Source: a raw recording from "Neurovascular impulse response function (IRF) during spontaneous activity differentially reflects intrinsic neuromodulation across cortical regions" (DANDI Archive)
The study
The authors use widefield imaging of dorsal cortex in awake, head-fixed mice to ask whether the coupling between spontaneous neuronal activity and haemodynamics depends on neuromodulation. Pupil, whisking and body movement track arousal.

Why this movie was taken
It is one of many resting-state recordings, not chosen for what it shows, and may be uneventful. Female Thy1-jRGECO1a mouse Thy1_302, with implanted cannula and a window over one hemisphere; no stimulus, no drug stated. Anterior is up, but the picture may be rotated or mirrored. Three panels show the same field: left, population neuronal calcium (jRGECO1a); middle, norepinephrine (GRAB-NE); right, total haemoglobin from reflectance (dilating vessels brighten). Brightness is change from each pixel's clip median, so static anatomy is removed; ranges are -4.3 to +11.6% dF/F, -3.0 to +3.2% dF/F and -2.7 to +2.8 uM. The 54 s excerpt has 181 frames, 0.3 s apart; in the middle and right panels every second frame is interpolated. Fluorescence was corrected for haemoglobin absorption, but vessel artefacts can remain; motion and bleaching were not corrected. Single cells are not resolved; scale not recorded. Pupil diameter was 17-20% of eye diameter until 40 s, 25% at 40-44 s, then 21-24%.

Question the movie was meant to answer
How do calcium, norepinephrine and blood volume vary over space and time during spontaneous activity, and how are they related?

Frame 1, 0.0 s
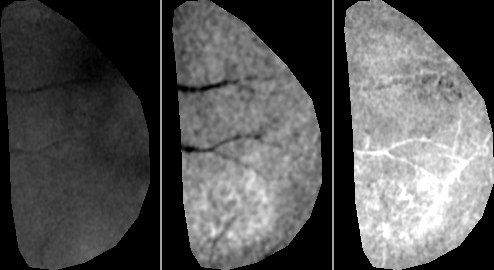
The dorsal cortex of one hemisphere is in a quiet, low-arousal state, with a small pupil (17-20% of eye diameter), but its posterior part already holds extra blood. Three linked parts are being followed: Thy1-positive neurons, mostly pyramidal cells, whose pooled spiking and dendritic activity raises jRGECO1a fluorescence; norepinephrine, released by widely branching locus coeruleus axons and sensed by GRAB-NE; and the vessels, whose total haemoglobin reports local blood volume. In other work, active neurons and astrocytes relax arteriolar smooth muscle, raising blood volume a second or so later, whereas norepinephrine can constrict vessels. The recording probes how these influences combine without a stimulus.

Neuronal calcium now sits near or below its clip median, lowest anterolaterally, so no large population event is under way. Norepinephrine is near its median, modestly higher posteromedially. Haemoglobin is raised across the whole window, by about 1.3 uM on average, and most in posterior parenchyma and along a branching surface tree. The lateral branch there is probably a dilated pial artery, whereas the trunk running to the midline could equally be a draining vein. With little concurrent calcium, the extra blood could be the tail of activity before the clip, though one frame cannot show that. The low GRAB-NE lines follow vessels and probably reflect imperfect haemoglobin correction or slight movement, not local loss of norepinephrine; the posterior GRAB-NE rise overlaps the blood signal and needs similar caution.

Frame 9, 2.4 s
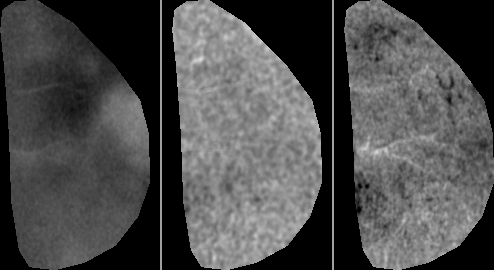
The cortical vessels are giving back their extra blood, while neurons fire in brief, mostly local bouts. Haemoglobin fell from about 1.3 uM above its median to 0.3 uM below it within 2.4 s. Anterior tissue emptied first, by 1.2-1.8 s, and posteromedial tissue followed, while the lateral surface branch and the posterior parenchyma it enters held on longest. Now only the medial trunk and its branches stay slightly raised. Arteriolar smooth muscle is probably regaining tone after an earlier dilation, which fits the suggested tail of prior activity.

Calcium first rose modestly and broadly, most in posterior cells at 0.9-1.2 s and anterolateral cells at 1.2-1.5 s, then fell back. Small patches followed: a posterolateral focus at 2.1 s and a lateral patch now, beside a quieter central zone. These are probably local cortical populations alternating between active and silent periods, as is common at low arousal; their blood response would be expected later.

GRAB-NE dropped about 1% across the window by 0.6 s, then climbed above its median as blood fell. Norepinephrine could favour the constriction, but every region moved together from sample to sample, and a mutant sensor designed not to respond to norepinephrine fluctuates almost as much in this kind of recording. The swing is therefore not evidence of release.

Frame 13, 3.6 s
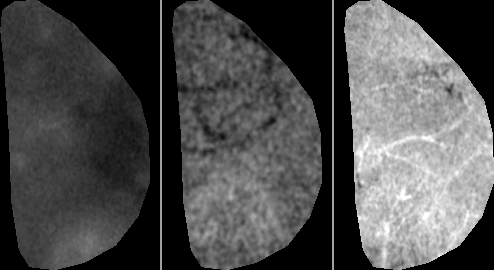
The cortical arteries are dilating again, so the earlier loss of blood was only a brief trough. Haemoglobin climbed across nearly the whole window after 2.4 s, and the signal extended along lateral and posterior branches that had been faint, as expected if upstream arteries widen and feed the parenchyma. The posteromedial deficit filled too, while a small cluster of anterolateral vessels stayed low although the tissue around it filled.

Neurons kept firing in short bouts: the lateral patch ended within 0.3 s, a posterior focus followed, then anterolateral and lateral ones at 3.0 s, and now a weak posterior one beside a quiet lateral zone. The blood rise is much broader than any single bout. It probably sums delayed responses to several, or includes a shared change in vascular tone.

GRAB-NE fell across most of the window after 3.0 s, most anteriorly and least posteriorly, once dilation had begun. A norepinephrine decline could therefore support the dilation but did not visibly trigger it. The dark vessel lines remain suspect as absorption artefacts.

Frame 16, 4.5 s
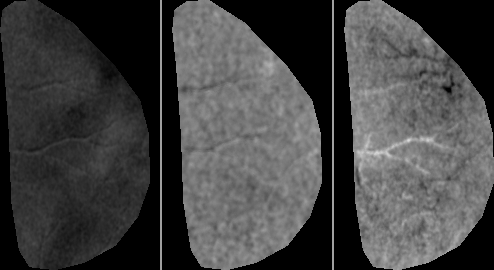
The vessels are shedding blood again, so the dilation was short-lived, but the fall is uneven. Haemoglobin dropped across posterior and lateral cortex mostly by 4.2 s. The lateral and posterolateral branches faded while the medial trunk and its first branches stayed high, and an anterolateral vessel network sank further below its median. Smooth muscle tone probably varies by arterial territory. The window-wide part of this swing is fast for muscle alone, so undersampled pulsation or motion may contribute.

Neurons kept up brief bouts: the posterior focus ended by 3.9 s as an anterolateral one appeared, followed by lateral activity at 4.2 s, both largely quiet now. The anterolateral blood deficit surrounding that bout shows no response yet, though it may simply be too early.

GRAB-NE evened out as posterior blood fell, again without a surge. The anterior decline I offered as support for dilation reversed within 0.6 s, so crosstalk or motion now seems likelier. Paired light and dark vessel edges in GRAB-NE and calcium favour slight brain movement.

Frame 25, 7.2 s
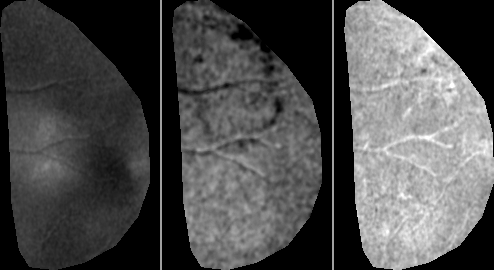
The vessels are dilating again, and this time the anterolateral surface vessels take part. That network, depleted even while the tissue around it filled at 3.6 s, rose above its median by 6.0 s, and blood volume then climbed across nearly the whole window to 7.2 s. Neurons had fired anterolaterally around 3.9 s and weakly again at 4.8-5.4 s, so the local rise fits a neurovascular delay of about 1-2 s. The window-wide part probably needs summed activity or shared arterial tone.

A compact posterolateral population fired at 4.8 s and gave way at 5.1 s to a narrow active band running from anterolateral to posterolateral cortex, as if excitation spread outward. After near-silence at 6.0 s, anterolateral and posterolateral populations fired together at 6.3 s. Activity was anterocentral at 6.6 s, then two medial populations fired strongly at 6.9 s and are weaker now. This could be propagation or separate bouts; the medial firing came after the blood rise had begun and cannot have started it.

GRAB-NE fell after 6.3 s, most sharply anteriorly. A norepinephrine decline would favour dilation, but it began after blood rose, and the vessel-like dark patches suggest absorption artefact. Paired vessel edges at 5.4 s indicate brain movement, so the medial trunk's brief fading at 6.0 s may not be vascular.

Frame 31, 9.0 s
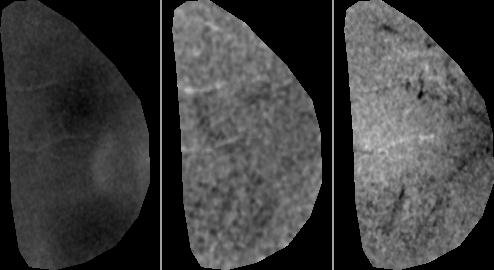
The vessels are giving back the widespread dilation, but medial cortex keeps its extra blood where neurons have been firing repeatedly. Haemoglobin fell anteriorly by 7.8 s, then across lateral and posterior tissue, leaving raised medial parenchyma and a short trunk segment. The two medial neuronal patches fell silent at 7.5 s, fired again at 7.8-8.1 s and faded by 8.4 s. Recurrence at the same sites suggests a repeatedly recruited local circuit rather than a single travelling wave. The retained blood fits a delayed response to these bouts, probably through local arteriolar relaxation, against a broader return of arterial tone.

Neurons are now quiet anterocentrally and posterolaterally, with a weak lateral crescent active; any blood response there should come later.

GRAB-NE rose briefly to 7.8 s and receded by 8.4 s. Norepinephrine release could favour the constriction, but the rise rests on one measured sample and is strongest along vessels with paired edges, so brain movement or imperfect haemoglobin correction is likelier. The pupil stayed small, giving no sign of arousal.

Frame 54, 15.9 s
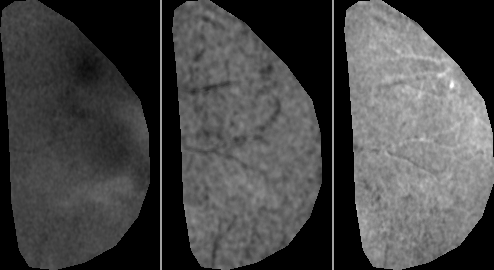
Cortical neurons broke from scattered bouts into one brief, widespread burst and then into an intense posterolateral one. At 9.3-9.6 s a lateral to posterolateral band fired and swept toward central cortex, before most cells fell silent around 10.8 s. Calcium rose across most of the window at 13.5 s, with an intense mediocentral focus and a smaller posterior one. By 14.7 s only a lateral patch was active; at 15.3 s a compact posterolateral population fired strongly beside silent anterolateral cells, and only a weak band remains there. Recurrent excitation probably synchronised these bursts, as in low-arousal cortex generally, and the pupil stayed small.

Blood volume answered selectively. About 1.2-1.5 s after the 9.3-9.6 s bout, haemoglobin peaked over lateral and posterolateral cortex and its surface branch at 10.8 s, as expected if active cells relax local arterioles. It was lowest anterolaterally at 11.4-12.0 s, where neurons had been silent since 9.9 s. The widespread burst earned no mediocentral peak, and the modest rise now is broad, most along anterolateral and lateral vessels, so shared arterial tone probably contributes. The 15.3 s burst should show its response later.

GRAB-NE was slightly higher at 14.7 s than now, too weak a change to call release; paired vessel edges at 12.6 s again indicate brain movement.

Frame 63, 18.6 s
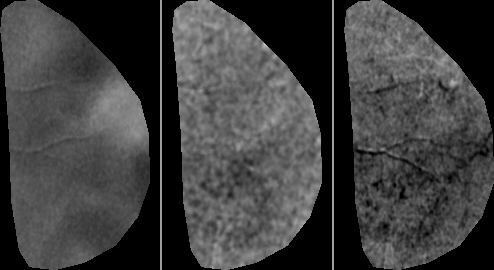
The cortical vessels shift from a sustained dilation to a marked loss of blood, while neurons keep moving their bouts around the cortex. The lateral surface branch filled by 16.8 s, about 1.5 s after the intense posterolateral burst, as a local response would. Haemoglobin stayed raised through 17.4 s, neared its median by 18.0 s and is now well below it centrally and posteriorly, with the lateral branch depleted too. Arterial smooth muscle is probably regaining tone across connected territories, although strong paired vessel edges at 17.4 and 18.0 s show brain movement, which may exaggerate the speed.

Neurons fired at the posterior margin at 16.2 s, more broadly at 16.8 s, anterolaterally at 17.7 s, and now strongly at the lateral margin. Anterolateral blood was the lowest in the window at 16.8 s but is now relatively spared, as delayed dilation after local firing would predict. Posterior tissue emptied despite its earlier bout, so local activity alone does not set blood volume. Any lateral response should come later.

GRAB-NE was slightly raised at 17.4 s while blood was high. It is now at its median anteromedially but lowest near the posteromedial blood deficit. This argues against local norepinephrine-driven constriction, unless haemoglobin correction created the dip.

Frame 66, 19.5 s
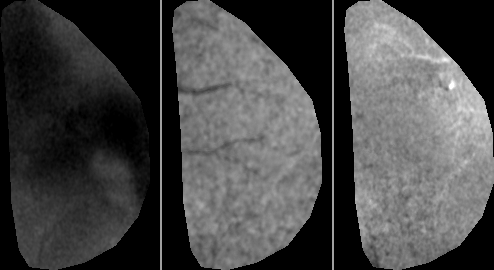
Cortical neurons drop from the strong lateral bout into widespread silence while the vessels refill. The lateral population faded by 18.9 s and was below its median by 19.2 s. Now it is among the quietest sites, together with anteromedial and central cortex, while a posterolateral patch stays near its median. Probably the cells entered a synchronised "down" state after firing, as seen in other low-arousal cortex. Rising haemoglobin absorption may deepen the lateral calcium dip, but blood is not especially high anteromedially.

Haemoglobin recovered broadly by 19.2 s and is now highest along anterolateral vessels and lateral tissue, with posterior cortex last to refill. The lateral gain is where a response to that bout was expected. Its onset within 0.6 s is early, so the earlier anterolateral firing, shared arterial tone or movement probably contributes.

GRAB-NE rose to 19.2 s and then eased. Its posteromedial dip vanished as blood returned, so my use of that dip against norepinephrine-driven constriction was weak: imperfect haemoglobin correction is likelier.

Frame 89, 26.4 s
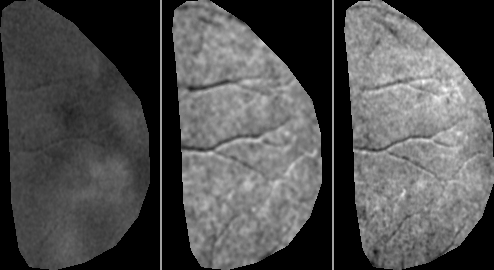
Anterolateral cortex now gives one of the clearer pairings of neuronal firing and dilation in this clip. Straight out of silence, anterolateral and posterolateral populations fired together at 19.8 s, and medial cells followed 0.3 s later. The anterolateral cells then fired repeatedly at 21.0-21.9 s. By 22.8 s they had faded and haemoglobin peaked over the same territory, 2.8 uM above its median, about 1 s after their last bout, as expected if active cells relax local arterioles. Haemoglobin rose more weakly elsewhere, then fell by 24.0 s, lowest medially.

At 25.2 s a compact posterolateral population fired strongly while anterolateral cortex was silent, and at 25.5 s an equally strong focus flared in more central and medial cortex. Excitation probably passed between these connected areas. Only a weak posterolateral patch remains. Blood has since risen anterolaterally and over central and medial tissue, about 0.9 s after the central burst, with little excess posterolaterally, so shared arterial tone probably adds to any local response.

GRAB-NE was mostly below its median at 22.2-25.2 s and is slightly above it now. Blood was high, then low, during that stretch and is raised now, so they show no consistent inverse relation. The jagged anterolateral GRAB-NE loss at 22.8 s borders the blood peak and is probably a correction artefact; paired vessel edges now indicate brain movement.

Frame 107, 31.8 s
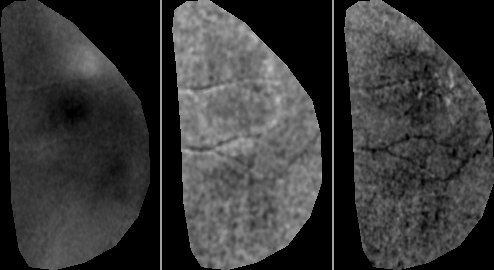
Posterolateral cortex now gives the clearest neurovascular sequence so far. A compact neuronal population fired intensely at 27.3-27.6 s and was below its median by 28.2 s, when haemoglobin had risen in the overlying territory, about 1 uM more than in the rest of the window. By 29.1 s the added blood stood out along the surface branch there, and by 30.0 s that branch was depleted. Active cells probably relaxed local arterioles and then the connected pial artery, with muscle tone returning quickly. The weaker and briefer 25.2 s bout left no such peak, so burst strength or duration may matter.

Anterolateral neurons fired at 28.8-29.1 s, and local vessels filled by 30.6 s. Blood has since fallen across the window, emptying the connected arterial tree and leaving small anterolateral remnants. Neurons meanwhile passed activity along: a posterolateral focus at 31.2 s became a band nearer central cortex at 31.5 s, and the anterolateral population fires now beside a silent central zone.

GRAB-NE fell about 1% in the first half of this blood loss and has only returned to its median now. It was slightly raised at 28.2-28.8 s during dilation, and the pupil stayed small, so nothing here supports norepinephrine-driven constriction.

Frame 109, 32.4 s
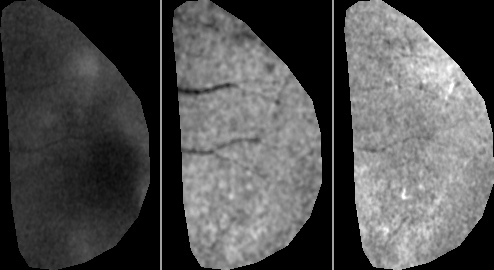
The cortical vessels refill almost as abruptly as they emptied, most strongly over the anterolateral population that was firing at 31.8 s. Haemoglobin rises above its median across most of the window. The lateral branch recovers, but the medial trunk stays slightly depleted, so connected segments do not regain blood equally. Earlier anterolateral firing probably relaxed local arterioles, adding to a shared rise. A window-wide swing within 0.6 s is fast for smooth muscle, however, so undersampled pulsation or movement may contribute; paired GRAB-NE vessel edges at 31.8 s have since given way to dark lines.

Neurons end the anterolateral bout gradually, leaving a weak remnant. The silent central population recovers by 32.1 s, while lateral to posterolateral cells fall into deeper silence. Blood rises over these quiet cells too, so the refill is not simply local coupling.

GRAB-NE eases at the anteromedial edge but rises over the rest of the window, where blood also rises. With blood and GRAB-NE increasing together, a fall in norepinephrine cannot explain the dilation, although residual haemoglobin correction error could shape both changes.

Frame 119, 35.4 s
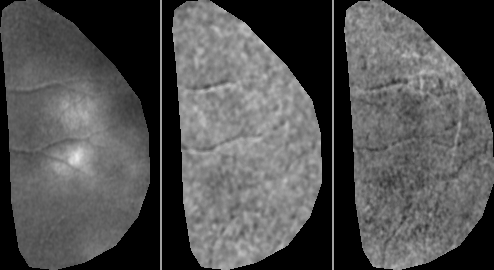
Cortical neurons shift from modest lateral bouts to intense, focal bursts while the vessels give back most of their blood. Lateral cells fired along a crescent at 33.3-33.6 s, and a posterior patch followed at 33.9 s. At 34.8 s a posterolateral population fired intensely while anterior and anterolateral cells were deeply silent. Within 0.3 s that silence lifted as lateral and central cells fired, and now two medial populations lead. Each step lies next to the last, and a posterolateral burst was also followed by central or medial firing at 19.8 and 25.2 s. Spread between connected areas is therefore more likely than separate recruitment.

Haemoglobin peaked anterolaterally at 33.0 s, fell by 33.6 s and is now low centrally and medially. The decline began before the large burst. The anterolateral vessels and part of the lateral network remain raised, fitting delayed dilation after lateral firing, but paired vessel edges at 34.8 s show brain movement. Posterolateral and medial responses should come later.

GRAB-NE is higher now than at 34.8 s, but it rose after blood began falling and is not highest over the deficit. Norepinephrine-driven constriction therefore remains unsupported, and the small pupil shows no arousal.

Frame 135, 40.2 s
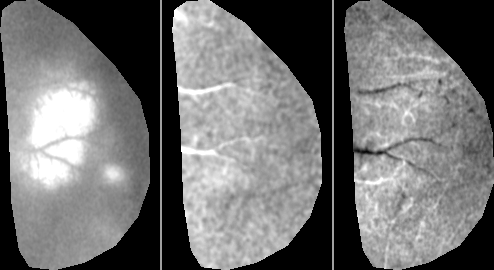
Medial cortical neurons break into by far the strongest burst so far, as the mouse probably leaves its quiet state. The paired medial populations kept firing at lower levels until 36.6 s, paused, fired again at 37.8-38.4 s with a third, more lateral focus, and paused at 38.7 s. They reignited at 39.3 s alongside a broad posterior rise, and now fire intensely with a compact posterolateral population. Whisking is high from 38 s and strongest from 40 s, when the pupil widens. Arousal or whisker-related sensorimotor input may therefore drive the burst; body movement is no greater than in earlier quiet stretches.

Haemoglobin rose broadly by 36.0 s, most anterolaterally, with no excess over the site of the 34.8 s posterolateral burst, so shared tone fits better than a local response. It was low at 37.8 s and is now raised in medial and posterior parenchyma, probably the start of the burst's own response. The medial trunks have been depleted since 39.6 s; they converge on the midline and are probably veins.

GRAB-NE climbed almost 2% across the whole window from 37.2 to 38.4 s, dipped at 39.0 s, and has been high again since 39.6 s. Locus coeruleus firing precedes pupil dilation by about 2 s in other work (PMC7963470), so diffuse norepinephrine release fits. However, a mutant sensor designed not to respond to norepinephrine also brightens about 1% as the pupil widens, and its brightest lines likewise mirror depleted trunks, so haemoglobin error may contribute much of it.

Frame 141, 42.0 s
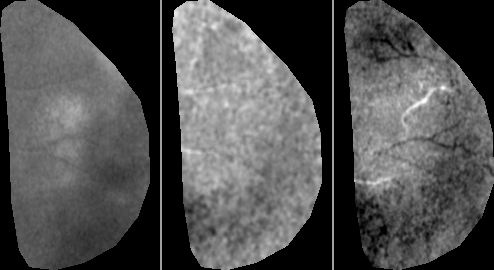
The strong medial burst now brings its blood response, but only the arteries serving that territory keep it. Haemoglobin surged by 40.8 s over the medial populations, to about 2 uM, along a winding surface artery from the lateral side and another from the midline, 1-1.5 s after firing intensified. Active cells probably relaxed local arterioles, and dilation spread upstream. The medial trunks refilled only as these arteries widened, supporting my venous reading.

By 41.4 s anterior and lateral cortex had lost blood, and posterior cortex has followed, while both arteries and medial tissue stay raised, though less so by now. The medial populations only dipped at 41.1 s, refired strongly at 41.4-41.7 s and are now subsiding. Nearly 3 s of firing may have prolonged the dilation. Brief posterior (40.8 s) and posterolateral (41.1 s) bouts earned no comparable response.

With the pupil at 25%, arousal-linked norepinephrine could be constricting the surround; one proposal is that it directs blood to active areas in this way (PMC12516802). GRAB-NE remains above its level before 38 s in most regions, including anteriorly where blood is low. It is lowest posteromedially, where blood is also low, so it explains at most part of the loss. Its medial rise overlapped the burst and may be calcium or haemoglobin crosstalk.

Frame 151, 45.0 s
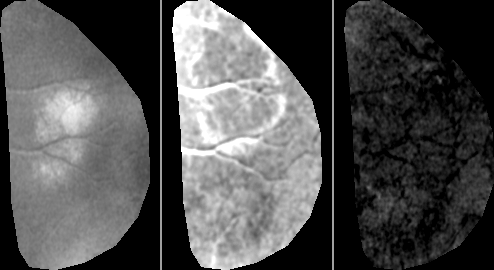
The medial neuronal populations reignite in a second, much briefer burst while blood volume collapses across the window. Medial cells were nearly quiet at 42.6 s, then weaker bouts moved among medial, lateral and posterolateral cortex. Anterolateral and lateral cells fired at 44.7 s, just before the paired medial foci flared. The pupil remains larger than before 40 s, so arousal or movement may be re-engaging this circuit.

The earlier blood response wound down first: the winding artery narrowed and the midline artery faded by 43.5 s, while the medial trunk filled intermittently, consistent with venous drainage. Posterior and lateral blood had recovered by 43.8 s. The later fall began modestly by 44.4 s, then reached about 2 uM below the median almost everywhere within 0.6 s, too fast for smooth muscle alone. Movement or altered illumination probably contributes.

GRAB-NE climbed across the window from 42.0 to 43.8 s, dipped at 44.4 s and is high again, most anteriorly and along vessels. Sustained norepinephrine release could lower arterial tone's set point toward constriction, yet posterior blood recovered during the climb, and paired trunk edges and vessel-shaped bands implicate movement and haemoglobin correction. GRAB-NE is not highest over the burst's core, weakening my earlier calcium-crosstalk suggestion.

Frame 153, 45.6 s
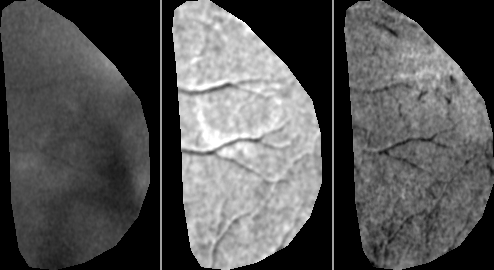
The medial burst collapses to ordinary background activity, and blood volume rebounds before a local response to that burst is evident. Medial calcium fell sharply within 0.3 s, with the posterior member of the pair fading last. Lateral to posterolateral cells drop below their median, but most populations settle near it and an anterolateral margin is weakly active, so this is local quiet, not a cortex-wide silent state. Inhibition or the loss of recurrent drive probably ended the burst.

Haemoglobin returned most of the way toward its median across the window within 0.6 s, most fully anterolaterally, while posterior cortex and the presumed medial veins stay depleted. So quick and shared a recovery favours movement or altered illumination in the preceding collapse. No medial peak has appeared, but a response would be expected nearer 46 s.

GRAB-NE is now broadly and more evenly raised, about 1.6% above its median and as high as at any earlier time. With the pupil still enlarged, this is a better candidate for diffuse norepinephrine release, but blood is rising, so it does not track renewed constriction. The trunks' bright-to-dark reversal and the persistent band around medial cortex remain suspect artefacts.

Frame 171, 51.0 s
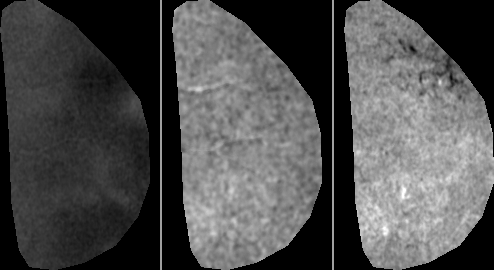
The medial circuit keeps reigniting, but its short bursts win little local blood. The paired medial populations fired at 46.5 s, yielded to an intense posterolateral burst at 47.4 s, and fired again at 48.0-48.3 s. Lateral, central and posterolateral cells fired together at 49.5 s, medial cells weakly followed at 50.1 s, and most cells are now silent. This alternation suggests that the areas are recruited in turn.

Medial blood rose only about 0.4 uM above its surround near 47.4 s, against about 1.5 uM after the long burst of 39.3-42.0 s. Each recent burst lasted under 1 s and carried roughly a tenth of that calcium, so weak drive may suffice to explain the small response. The posterolateral burst, though intense, earned no clear local excess either. Haemoglobin instead fell throughout the window by 48.0 s, recovered by 49.2 s, dipped, and is now raised laterally and posteriorly. That breadth suggests shared arterial tone. Anterolateral vessels stay depleted beside neurons mostly quiet since 49.2 s, as reduced local drive would predict.

GRAB-NE fell by 46.2 s but stayed above its level before 38 s, rising again at 48.0 s as blood dropped. That could favour constriction, but posterior GRAB-NE was low where blood was lowest, and the bands around medial cortex remain suspect artefacts.

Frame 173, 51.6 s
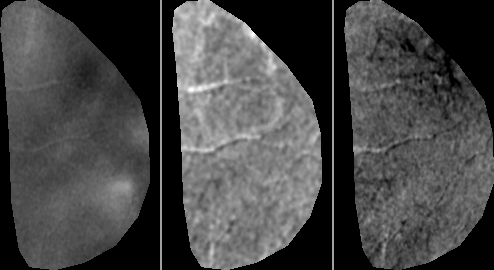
The cortical neurons leave their silence in several areas at once, then activity shifts from lateral to posterolateral cortex. At 51.3 s the lateral population fires strongly alongside weaker posterolateral and anteromedial groups, while posterior and anterolateral cells stay quiet. By 51.6 s the lateral group has faded, the posterolateral focus has strengthened and the posterior cells have recovered. Both sites were already active at 51.3 s, so linked recruitment fits better than a single travelling wave.

Blood volume falls across the window within 0.6 s, deepest along the anterolateral vessels beside still-quiet neurons. This is too soon to be a response to the new bursts, and paired trunk edges point to brain movement. The lateral and posterior blood rise at 51.0 s vanished so quickly that my summed-response explanation is now less likely.

GRAB-NE rises anteriorly, where norepinephrine could favour constriction, but posteromedial blood also falls without a matching rise. The bright vessel lines and bands probably reflect movement or imperfect haemoglobin correction.

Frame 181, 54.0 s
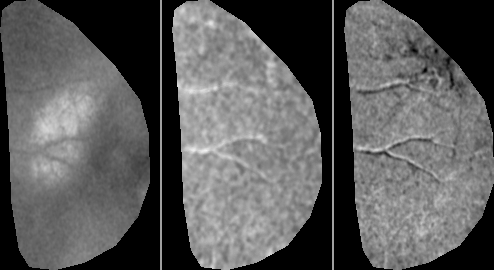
The paired medial populations reignite in another burst as the clip ends, too late for their blood response to be seen. Activity first moved from the posterolateral focus to a central-lateral patch at 51.9 s, then back to a posterolateral crescent at 52.5-53.1 s. Medial cells stirred at 53.1 s, fired by 53.4 s, strengthened by 53.7 s and are still active, while anterolateral neurons have left their long silence. Recurrent excitation probably amplified this weak start. Unlabelled vessels cross the active tissue as dark branches.

Haemoglobin recovered and peaked near 52.8 s, about 1.2-1.5 s after the lateral and posterolateral bursts. That fits delayed dilation, but blood also rose anteriorly, so shared arterial tone probably contributed. It is now near its median, with anterolateral vessels depleted again. Paired trunk edges indicate movement.

GRAB-NE has swung around its median since 52.2 s, well below its level at 42-46 s, while the pupil is partly recovered. It was slightly raised at 52.8 s when blood peaked and fell together with blood by 53.4 s. A brief norepinephrine release is therefore not needed to explain that loss of blood.

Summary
Cortical neurons, vessels and norepinephrine form a coupled system: in other work, firing relaxes arterioles within a second or so, while norepinephrine can constrict them. Until about 38 s, with a small pupil, neurons fired mostly in brief local bouts, punctuated by one widespread burst (13.5 s) and near-silences (10.8, 19.5 s). Posterolateral bursts were often followed 0.3 s later by central or medial firing (19.8, 25.2, 34.8 s). Blood volume started high, most posteriorly (0.0 s), then rose and fell across most of the window every few seconds. Local responses were superimposed posterolaterally (10.8, 28.2-29.1 s) and anterolaterally (22.8 s).

GRAB-NE climbed across the whole window at 37.2-38.4 s and stayed mostly raised until about 50 s; whisking increased and the pupil widened from 40 s. Paired medial populations fired intensely at 39.3-42.0 s. Medial tissue and two surface arteries filled by 40.8 s and stayed raised at 42.0 s while anterior and posterior cortex lost blood. The medial circuit burst again around 45.0, 46.5, 48.3 and 53.4-54.0 s, but briefly and with little local blood; the clip ends too early to judge the last burst.

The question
The movie answers it partly. Calcium was focal and fast, whereas blood volume mixed local responses with near-global swings. Once the shared part is removed, local calcium led local blood by about 0.9-1.2 s (correlation about 0.4). Gain varied: posterolateral bursts at 9.3 and 27.3 s gained 0.6-1.0 uM of extra local blood, similar ones at 34.8 and 47.4 s almost none.

GRAB-NE changed on two timescales. Its sample-to-sample swings were shared by all regions, matched those of a mutant sensor, and had no consistent relation to blood before 38 s. Its slow rise averaged 1.1% at 38-50 s, while mean blood fell about 0.5 uM, the inverse relation expected of norepinephrine-driven constriction. This is one episode, calcium rose too, and a mutant sensor designed not to respond to norepinephrine also brightens about 1% as the pupil widens and blood falls. In another recording of this mouse under noradrenergic blockade, a pupil dilation came with a broad blood rise instead, which favours constriction, although calcium also rose more there. Movement, haemoglobin-correction errors, interpolation and a narrow arousal range prevent a test of whether norepinephrine changes coupling.

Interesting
1. The same paired medial populations reignited repeatedly, more strongly after arousal rose (6.9, 35.4, 39.3-42.0, 45.0, 54.0 s). They may form a recurrent sensorimotor circuit engaged by whisking. I am confident of the recurrence, unsure of its cause. Aligning bursts with single whisks, registering an atlas and silencing one site would test this.

2. The long medial burst brought about 1.5 uM of extra medial blood; the 45.0-46.5 s bursts, each with about a tenth of the calcium, were followed by 0.4 uM, barely above earlier fluctuations. Burst duration may explain this without any change in coupling, but the unequal posterolateral responses suggest that gain also varies. Repeated matched optogenetic bursts, with arteriole diameter measured by two-photon imaging, would separate the two.

3. At 42.0 s, blood fell around the dilated medial territory while GRAB-NE was raised anteriorly but not posteromedially. Noradrenergic surround constriction (proposed in PMC12516802), diverted flow or an independent fall in blood could explain this. I am fairly sure of the pattern but unsure of the mechanism. Measuring surround arteriole diameter and flow, with and without local adrenergic block, would separate these.

